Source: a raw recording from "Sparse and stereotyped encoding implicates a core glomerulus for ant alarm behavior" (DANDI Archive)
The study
The authors image odour-evoked calcium signals in the antennal lobe, the first smell centre of the brain, in living clonal raider ants (Ooceraea biroi). They ask how alarm pheromones are represented across glomeruli and how alike this is between individuals.

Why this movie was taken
It is one of many recordings in the unilateral alarm pheromone set, made to compare odours, concentrations and ants; it was not chosen for what it shows. A worker aged 98-104 days expresses GCaMP6s in olfactory sensory neurons, whose axons end in glomeruli; brightness rises with calcium. 6-methyl-5-hepten-2-one (0.75%) is given from 2.3 to 7.3 s. Two-photon imaging of the right lobe, 40 volumes at 0.83 per second, 0 to 47.18 s; 0.385 µm per pixel, no printed clock or scale bar. Up is lateral and right anterior, though the picture may be rotated or mirrored. Left: fluorescence, dim planes brightened. Right: rise over the first two volumes, black 0% or less to white +190%; falls are hidden, and movement or depth drift can cause speckle, patches or bright edges. Both are maximum projections of 8 of 33 planes (35-140 µm deep, 15 µm apart), so depth is lost and structures between planes may be missed. Sideways movement was corrected, bleaching was not.

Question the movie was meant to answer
Does fluorescence in the antennal lobe change around the odour pulse, and if so where, when and for how long?

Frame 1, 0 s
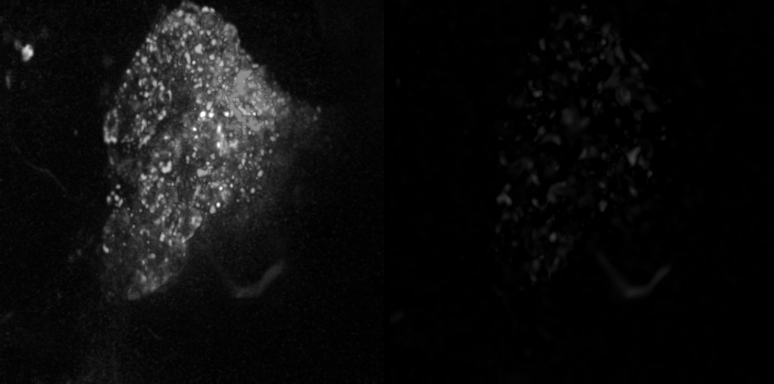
The antennal lobe is at rest, before any odour has been given. The labelled mass is made of olfactory sensory neuron axons, which carry signals from the antenna and end in glomeruli, the compact knots of neuropil where they synapse onto projection neurons and local interneurons. In insects generally, neurons sharing a receptor converge on the same glomerulus, so an odour becomes a spatial pattern; clonal raider ants have roughly 500 glomeruli. When receptor channels open in the antenna, spikes travel down these axons, calcium enters their terminals and GCaMP6s brightens. The map therefore reports sensory input, not the output of the lobe.

From 2.3 s, the experiment tests which glomeruli receive input driven by 6-methyl-5-hepten-2-one, a ketone that serves as an alarm signal in some other ants.

Resting GCaMP6s already reveals the lobe as a field of puncta and ring-like outlines, with a more diffuse bright area toward the anterior edge. These are probably axon bundles, terminals and glomerular rims, and their brightness also depends on reporter level, so bright need not mean active. This volume is part of the baseline, and its faint, scattered rises form no coherent glomerular pattern; noise or slight movement explains them as well as spontaneous activity.

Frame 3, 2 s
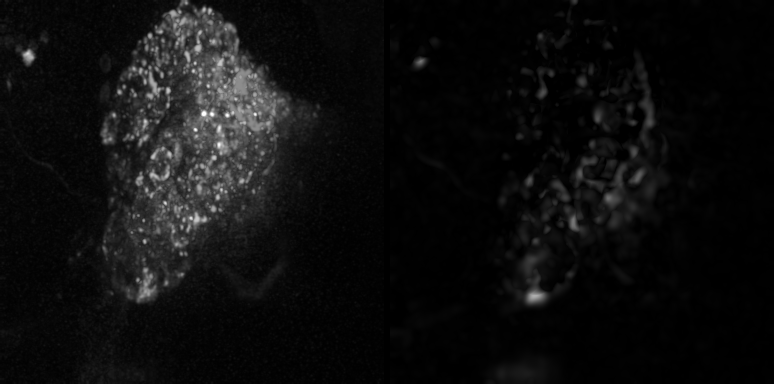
The lobe is right at the start of odour delivery: at 0.83 volumes per second this third volume is taken at about 2.4 s, so sensory axons could only just be receiving their first input. GCaMP6s signal has risen most at the medial tip, where a compact spot brightens with a weaker haze beside it, and more patchily through the medial half and anterior margin.

An early calcium response at the tip is possible, since calcium entry and GCaMP6s can brighten terminals within a fraction of a second. But movement of the brain in depth competes strongly. A ring-like profile, probably a glomerular rim, had already come into view at about 1 s, before odour, and the anterior-edge band began then too. A bright body outside the lobe also appears to rise now, and much of the change inside follows thin edges. The medial tip is therefore only a candidate; a true response should persist and fill a glomerulus-sized area.

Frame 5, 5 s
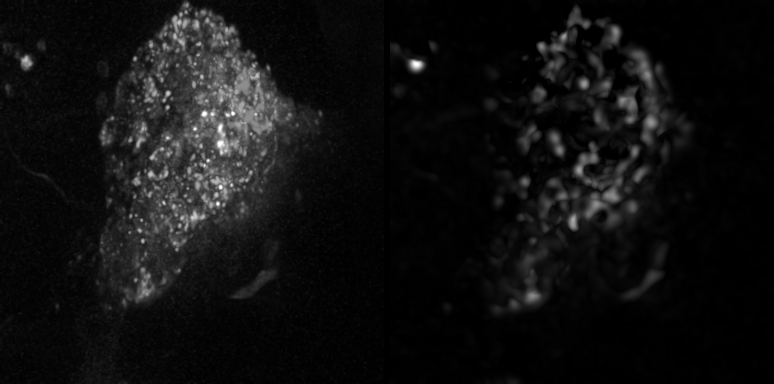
Halfway through the odour pulse, sensory input to the lobe may be rising, but no glomerulus yet stands out as clearly driven. GCaMP6s increases have become stronger and more numerous through the lateral and anterior lobe, mostly as specks, arcs and partial rims instead of filled glomeruli.

The brain is probably shifting in depth, bringing different axons into the sampled planes. The ring-like glomerular profile in the medial half has lost much of its outline, and a strand outside the lobe has changed shape from one volume to the next. The bright body beyond the lobe dims at about 3.6 s and brightens again by 4.8 s. The ketone should not alter these outside structures in this way.

The medial-tip candidate is weaker: its haze spread over a broader area at 3.6 s, then shrank and dimmed while odour continued. Sensory adaptation could do this, but so could movement. A few central spots and an arc persist across volumes, so a weak response remains possible.

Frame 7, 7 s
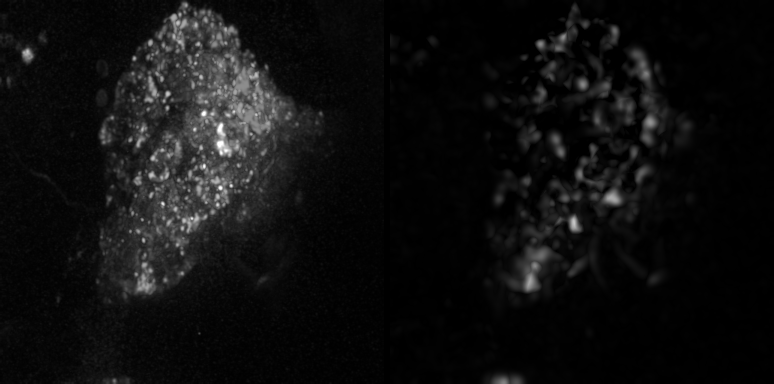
The ketone is still being delivered until about 7.3 s, and sensory input at the medial tip is again the best candidate for a response. GCaMP6s there strengthens by 6.0 s and stays raised at 7.2 s, with a compact spot and a broader haze beside it. The haze grows while the strand beyond the lobe keeps its shape, so movement alone explains it less well. This weakens the earlier reading that the tip was fading through adaptation.

Two compact central spots also stay raised through the interval, as continued calcium entry into a few terminals would produce, although a lasting depth offset could do the same.

The rest of the lobe argues for movement. Many arcs and specks strengthen at 6.0 s and fade by 7.2 s, as the strand outside gives way to faint new ones and the ring-like glomerular profile sharpens. The brain has probably shifted depth again, so the tip's rise at 7.2 s is not clean evidence. Whether it outlasts the odour is the next test.

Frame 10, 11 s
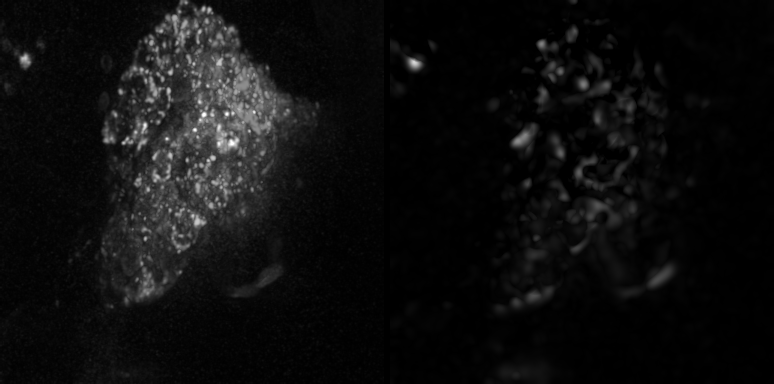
Sensory axons are probably starting to drive a posterior glomerulus, about 2 to 4 s after the ketone stops at 7.3 s. Its GCaMP6s rise grows from about 15% at 8.4 s to 30% at 9.6 s and 50% at 10.8 s, filling an oblique cluster of terminals already visible at rest, and by then it is the strongest rise of its size in the lobe. Its raw fluorescence is also about 25% above the volume at 2.4 s, which samples a broadly similar depth, so movement alone explains it poorly. A fainter, rounded rise appears in the anterior-central lobe at 9.6 s. In a related study of this ant, peak responses were measured over volumes 9-14 of each trial (PMC11265976), so such a delay is not unusual.

The medial tip instead fades: its haze is still raised at 8.4 s, clearly weaker at 9.6 s and mostly gone by 10.8 s. The brain still shifts in depth, but structures outside the lobe look similar at 7.2 and 9.6 s, and again at 8.4 and 10.8 s, with weaker haze at the later time in both pairs. Calcium clearance from its terminals is therefore possible there too.

A hood-shaped arc in the medial half comes and goes with those outside structures, so it is probably movement.

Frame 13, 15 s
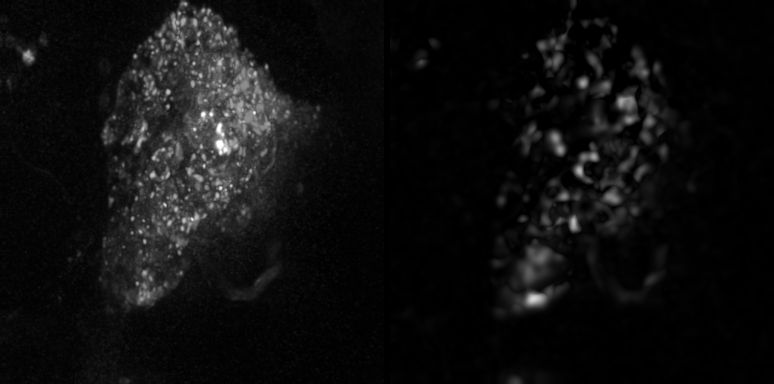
Medial tip input does not simply decay after the ketone. GCaMP6s there recovers as a broad patch at 12 s, weakens somewhat at 13 s, and by 15 s is strong again, with a bright spot at the lobe's edge, about 7 s after the odour stopped. The strand outside the lobe has a similar shape at 11 and 13 s, yet the haze is stronger at the later time, so my earlier pairing no longer supports a clean post-odour decay.

Spontaneous or delayed firing of sensory axons could cause this return, but depth drift probably contributes much of it. By 15 s the ring-like glomerular profile has been lost from the medial half, the strand outside has become a thin loop, and rises have strengthened across much of the lobe at once. Such widespread rims and patches look more like different tissue entering the planes than selective glomerular input. The tip remains a candidate for activity, but its link to the odour is now weaker.

The posterior glomerulus loses about half its rise at 12 s and then stays near 20%. The brain has returned to a view much like that at 8.4 s, so less of this glomerulus may simply be sampled, and its input cannot be judged from this fall.

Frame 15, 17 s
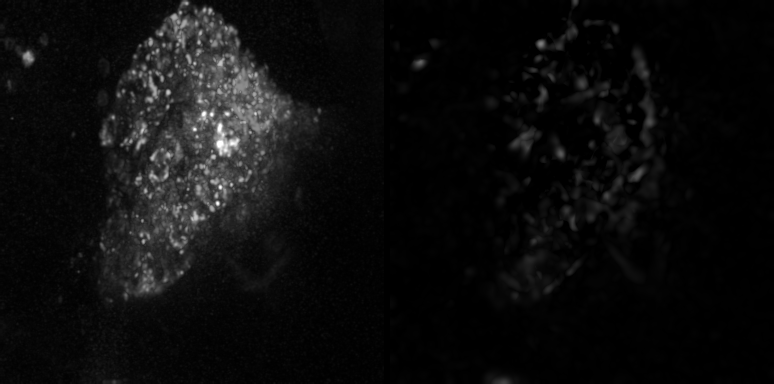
Most of the lobe is returning toward its baseline signal, about 10 s after the ketone stopped, while the posterior glomerulus stays raised. Its GCaMP6s rise is about 30% at both 16 and 17 s, slightly above 15 s, although the mean rise over the lobe halves. It sits on the cluster of terminals that brightened at 11 s, so continued weak sensory input is likelier than a leftover depth offset. A faint, rounded rise also remains in the anterior-central lobe, as at 9.6 s, and could be weak input to a second glomerulus.

The medial tip falls with the rest. Its bright spot flattens into a rim and its haze weakens by 16 s; by 17 s only faint haze and thin edge lines remain. The partial rims through the centre mostly hold at 16 s, then collapse by 17 s. This near-common fall, too fast for bleaching, suggests that the brain is settling closer to its starting depth, and the strand outside the lobe supports that: its loop becomes one stronger limb, then a faint V.

The tip's revival at 15 s therefore looks more like movement than delayed firing. A band along the anterior margin also fades less, probably from a residual offset.

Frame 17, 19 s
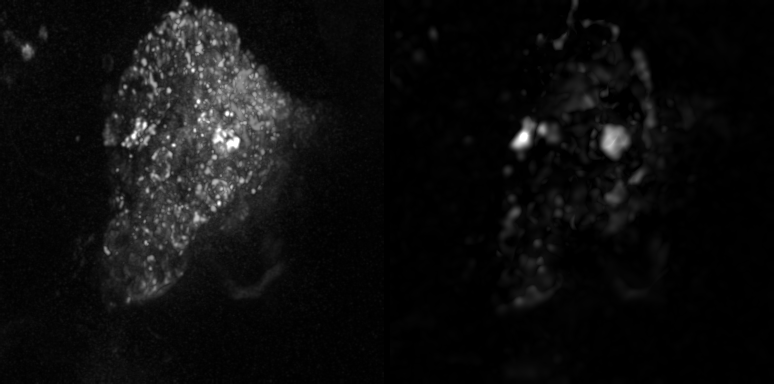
Sensory axons now appear to drive a few individual glomeruli strongly, the clearest calcium response so far. Between 18 and 19 s, GCaMP6s rises from about 15 to 120% in the posterior glomerulus, from near zero to about 50% in a small neighbour just anterior to it, and from about 15 to 100% across a rounded, filled area about 10 µm wide in the anterior-central lobe. The two strongest rises sit on clusters of puncta already visible at rest, probably terminals of axons that have begun firing together and admitting calcium.

Movement alone explains this poorly: most surrounding tissue stays dim, and the view at 19 s is closest to the pre-odour one at 1.2 s, yet raw fluorescence at the three sites is now about 25 to 75% higher. The view does change between 18 and 19 s, however, so part of the suddenness may be these glomeruli coming better into the sampled planes. The medial-edge and central patches at 18 s appear as the strand outside the lobe changes shape, so those are probably depth shifts.

The step comes about 12 s after the stated odour offset, but the posterior site had been weakly raised since about 10 s, so input probably did not begin here. A slow build-up after the odour, late odour arrival and spontaneous firing could each contribute. The medial tip is no longer the best candidate.

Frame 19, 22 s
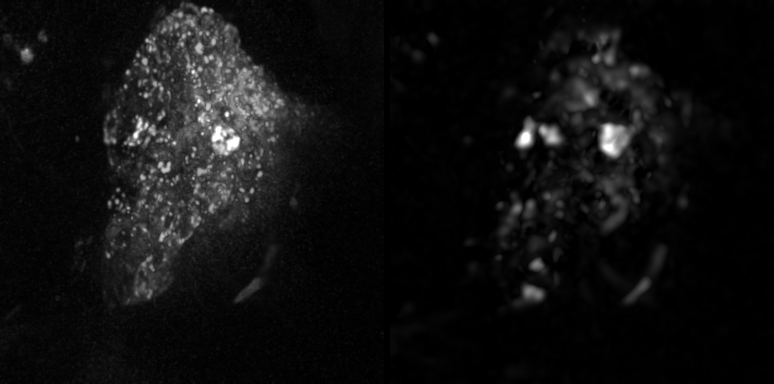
Sensory axons keep driving the same few glomeruli, so the rise at 19 s passes the persistence test. The anterior-central glomerulus stays filled for all three volumes and is brightest at 22 s, when its terminals form a cluster of bright clumps around a dimmer centre. The posterior spot dips at 21 s and recovers, while its small neighbour holds and then fills out at 22 s.

The 21 s volume is the most telling: the edge band and most other rises fade, yet all three sites remain, as expected if calcium keeps entering their terminals. Its view closely matches the pre-odour one at 0 s, and raw fluorescence at the three sites is about 40% higher than then, so the rise is not just displaced tissue. Sustained firing is likely, since GCaMP6s also lags calcium but would not by itself make the signal grow.

By 22 s the strand outside the lobe has changed to a straight limb, and haze spreads anteriorly and at the medial tip. Depth movement probably explains those rises and may exaggerate the late gain in the glomeruli. Slow build-up of a response that began weakly near 10 s, late odour arrival and spontaneous firing are all still possible.

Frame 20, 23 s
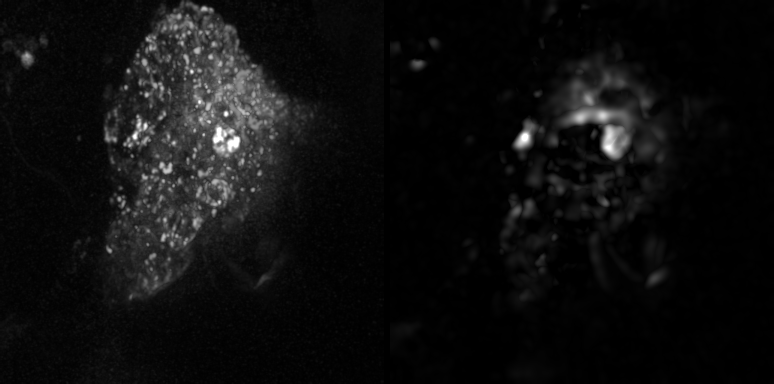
Sensory axons are still driving the anterior-central glomerulus and, a little less strongly than at 22 s, the posterior one. Both keep GCaMP6s high in the same clusters of terminals for a fourth volume, even as the surrounding pattern is redrawn. The medial-tip patch fades, the strand outside the lobe turns from a straight limb into a faint V and the ring-like glomerular profile returns, so the brain has probably shifted depth again. Survival through that shift strengthens the case for sustained calcium entry at these two sites.

The small neighbour loses nearly all its rise within one volume. Its axons may have stopped firing, but GCaMP6s usually fades more slowly, so movement probably contributes; my earlier count of three persistent glomeruli now rests firmly on two. A new smooth arc lateral to the anterior-central glomerulus borders a zone with no rise. It spans more than one glomerulus, so displaced tissue explains it better than selective input.

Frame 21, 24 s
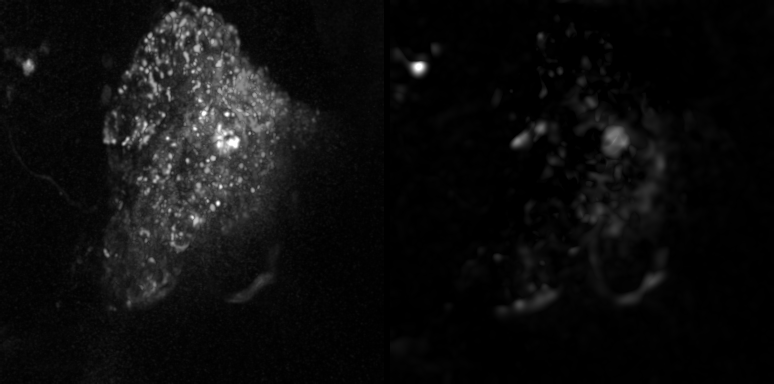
Sensory input to the anterior-central and posterior glomeruli continues in this fifth volume, although both look dimmer because the brain has moved. The anterior-central site keeps the same place and rounded, filled outline while its GCaMP6s rise halves, and the posterior spot shrinks to a dimmer oblique streak alongside it.

This is not a clean decay. The ring-like glomerular profile is lost, the strand outside thickens into a single limb, the bright body beyond the lobe brightens sharply, and the lobe as a whole looks less like the preceding volumes than like the views near 2 and 11 s. Compared with 11 s, the posterior streak has the same form and nearly the same raw brightness, while the anterior-central site is about 30% brighter. Slowing axon firing is therefore not needed to explain the dip, and the posterior glomerulus may already have been well driven at 11 s. The arc beside the anterior-central glomerulus all but vanishes in one volume, which supports displaced tissue over input, and the thin rise along the medial tip probably has the same cause.

A small spot is again distinct just anterior to the posterior one. If it is the earlier neighbour, its loss at 23 s was probably movement, not silenced axons, and a third active glomerulus is possible again.

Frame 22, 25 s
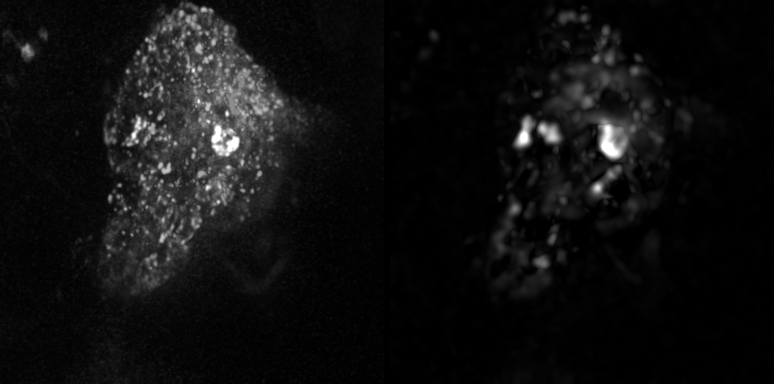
Sensory axons are still driving the anterior-central and posterior glomeruli in a sixth volume, and the shared dip at 24 s reverses at once, as expected of a depth shift. The anterior-central site rebounds sharply, with its terminals forming a bright ring of clumps around a dimmer centre and the strongest GCaMP6s rise along its posterior and medial sides. The posterior spot strengthens too, and its small neighbour becomes a bright, two-lobed cluster, restoring a third likely active glomerulus.

Depth probably exaggerates this gain: the strand outside the lobe returns to a faint V, the body beyond the lobe dims sharply, and weak haze spreads laterally. The strand was also V-shaped at 23 s, when the neighbour was almost dark, so renewed or stronger firing there is plausible, though a matching strand does not prove matching depth.

A new streak just medial to the anterior-central glomerulus could be a further input or displaced tissue; one volume cannot decide.

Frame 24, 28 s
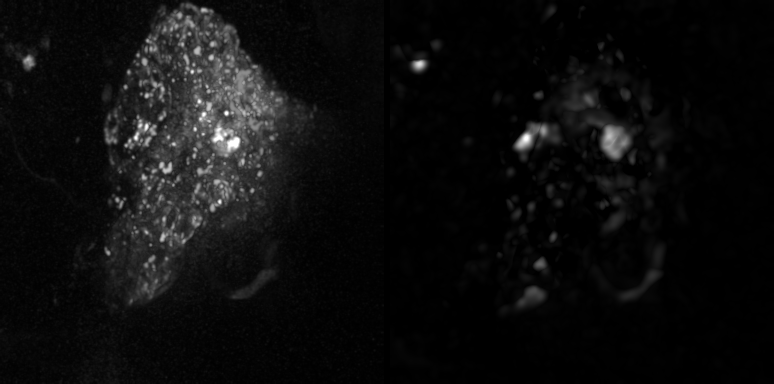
Sensory axons hold the three active glomeruli at full strength through 27 s, and all three remain raised but dimmer at 28 s, about 9 s after their abrupt rise. At 27 s the anterior-central ring of terminals, the posterior spot and its two-lobed neighbour barely change, although the strand outside the lobe has already gone from a V to a curved limb. That stability favours continued calcium entry and shows that the strand is an imperfect guide to depth in these glomeruli.

The drop at 28 s could be slowing firing, but it resembles 24 s: the body beyond the lobe brightens sharply, and the arc lateral to the anterior-central glomerulus, which had returned at 27 s, collapses. The anterior-central ring becomes a few clumps beside smoother fill, probably another section through the same glomerulus. A rebound would again point to depth.

The streak medial to that glomerulus has mostly gone by 27 s, so it was probably not sustained input. The patch at the medial tip is probably displaced tissue.

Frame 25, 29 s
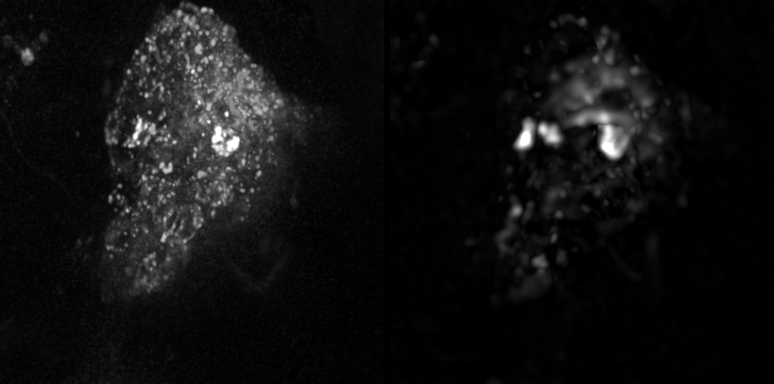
Sensory axons are still driving all three active glomeruli about 10 s after their abrupt rise, so the dip at 28 s was probably a depth shift, not slowing firing. The rebound is immediate: the anterior-central terminals again form a bright ring of clumps around a dimmer centre, strongest on the posterior and medial sides as at 25 s, while the posterior spot and its two-lobed neighbour refill and separate clearly.

The surroundings return with them. The strand outside the lobe goes back to a faint V, the body beyond the lobe dims, the medial-tip patch fades and the arc lateral to the anterior-central glomerulus reappears. Because similar views at 25 and 29 s show similar strength, input has probably held fairly steady between them. Repeated swings like these could come from muscle or gut movements pushing on the brain, though that is a guess.

The haze lateral to the arc surrounds a rounded area with no rise. Displaced tissue is likelier than broad new input, but weak activity there cannot be excluded.

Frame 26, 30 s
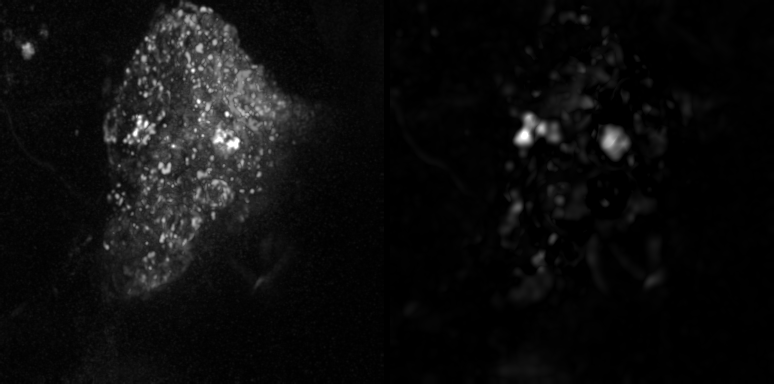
Sensory axons are still driving the anterior-central and posterior glomeruli, about 11 s after their abrupt rise, but the sampled view of them has changed. The anterior-central rise drops clearly and loses its bright posterior and medial sides, becoming a more even, rounded fill over a smaller group of bright terminal clumps. The posterior spot stays nearly as strong and its lateral lobe, present on and off since 19 s, brightens, while its neighbour dims and breaks into smaller spots.

Depth movement probably causes much of this. The lateral arc and its haze vanish within one volume, which again favours displaced tissue over broad input. The earlier ring-like glomerular profile fades while another rim appears medial to the anterior-central glomerulus, and the strand outside the lobe shortens and brightens at its bend.

Slowing input to the anterior-central glomerulus alone is possible. However, the body beyond the lobe does not brighten sharply as it did at 24 and 28 s, so this is not the same shift, and an immediate rebound is less assured.

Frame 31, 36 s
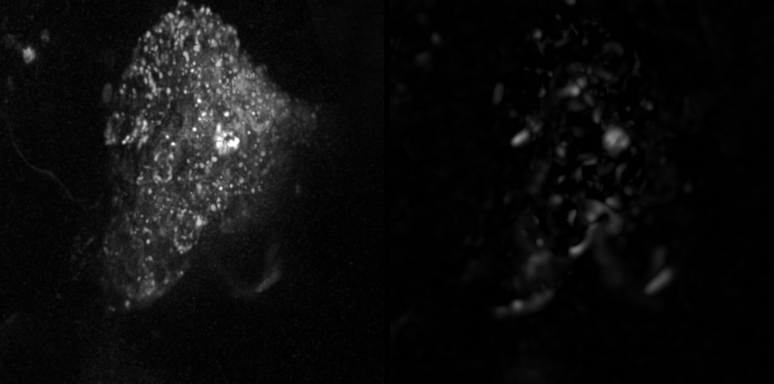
Sensory axons keep all three glomeruli active through 35 s, about 16 s after their abrupt rise, before GCaMP6s falls at every site by 36 s. The posterior rise stays near 120% except for a one-volume dip to 76% at 31 s, its lateral lobe remains bright from 33 to 35 s, and the anterior-central rise recovers slowly from about 76% at 31 s to 109% at 35 s. The two-part neighbour refills at 33 s, so its break-up at 30 s was not lasting silence. At 31 s the medial rises almost vanish while all three sites remain, and the strand outside the lobe then alternates between a limb and a loop, which again favours continued calcium entry.

The fall at 36 s comes with a large depth shift: the hood-shaped arc returns in the medial half, the medial rims are redrawn and the posterior clumps lose their form. The neighbour nearly disappears, as at 23 s. The new view resembles those at 11 and 24 s, and the posterior spot is again the same dim oblique streak, so most of the fall is probably a different section. The anterior-central terminals again form a ring of clumps, with a much weaker rise. Input there may be waning, but one volume cannot settle it.

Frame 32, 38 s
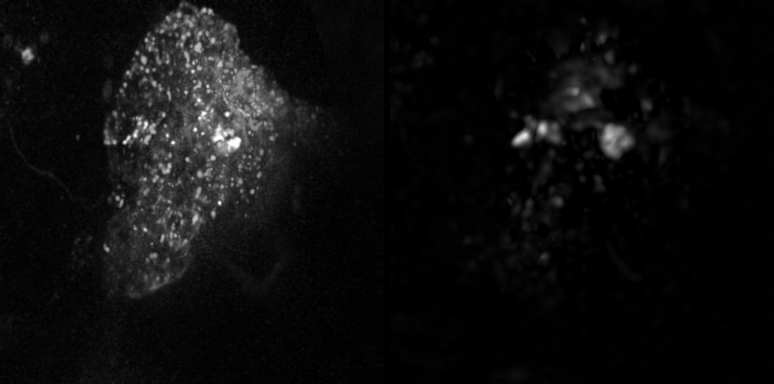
Sensory axons are still driving all three glomeruli about 18 s after their abrupt rise, so the fall at 36 s was probably mostly a depth shift, not waning input. GCaMP6s rebounds within one volume. The anterior-central glomerulus fills again as a rounded, lobed area over bright terminal clumps, the posterior spot strengthens to about two-thirds of its level at 35 s, and its two-part neighbour returns from near darkness.

Meanwhile the hood-shaped arc, the medial rims and the medial-tip edge fade, and the strand outside the lobe goes from a strong limb to a faint V. Active sites thus gain as displaced tissue clears, though a better-aligned view probably contributes to the gain. The haze lateral to the anterior-central glomerulus also returns around a zone with no rise, as in earlier V-shaped views, so it probably reflects depth instead of broad new input.

The signal now persists about 30 s after the stated odour offset. Lingering odour or ongoing spontaneous firing could sustain it. So could calcium release from stores inside the terminals: in fruit flies, a 5 s odour can leave sensory terminals raised for over 60 s (PMC3226658). This recording alone cannot separate them.

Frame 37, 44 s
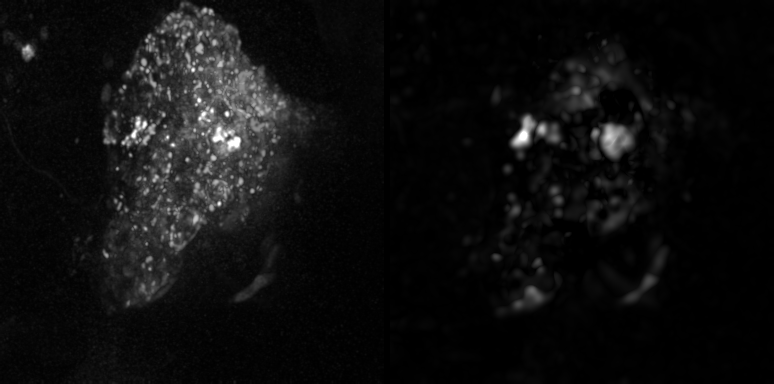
Sensory axons are still driving all three glomeruli about 24 s after their abrupt rise, and the posterior one returns to its earlier strength. Its GCaMP6s rise is only about 33% at 39 s and 41% at 40 s, then about 116 to 123% from 41 to 44 s, with the bright lateral lobe it also had at 30 to 35 s. That matches its level before the fall at 36 s, so no new gain in input is needed. In the low volumes it is reduced to the oblique streak seen at 24 and 36 s, probably a section through another part of the same glomerulus.

The other two sites do not follow it closely. The anterior-central rise drops at 39 s and partly recovers at 40 s, while the neighbour falls further at 40 s before refilling by 44 s. The anterior-central glomerulus also dims to about 32% at 42 s, just when the posterior one is strong, and refills at 44 s, too brief a dip to suggest silenced axons. A tilt of the brain could move the two sites through the planes in opposite ways. Patches medial to the anterior-central glomerulus and at the medial tip come and go with the strand, so they are probably displaced tissue.

The haze lateral to the anterior-central glomerulus returns at 44 s beside a strong limb, so my link between that haze and V-shaped views was too strict.

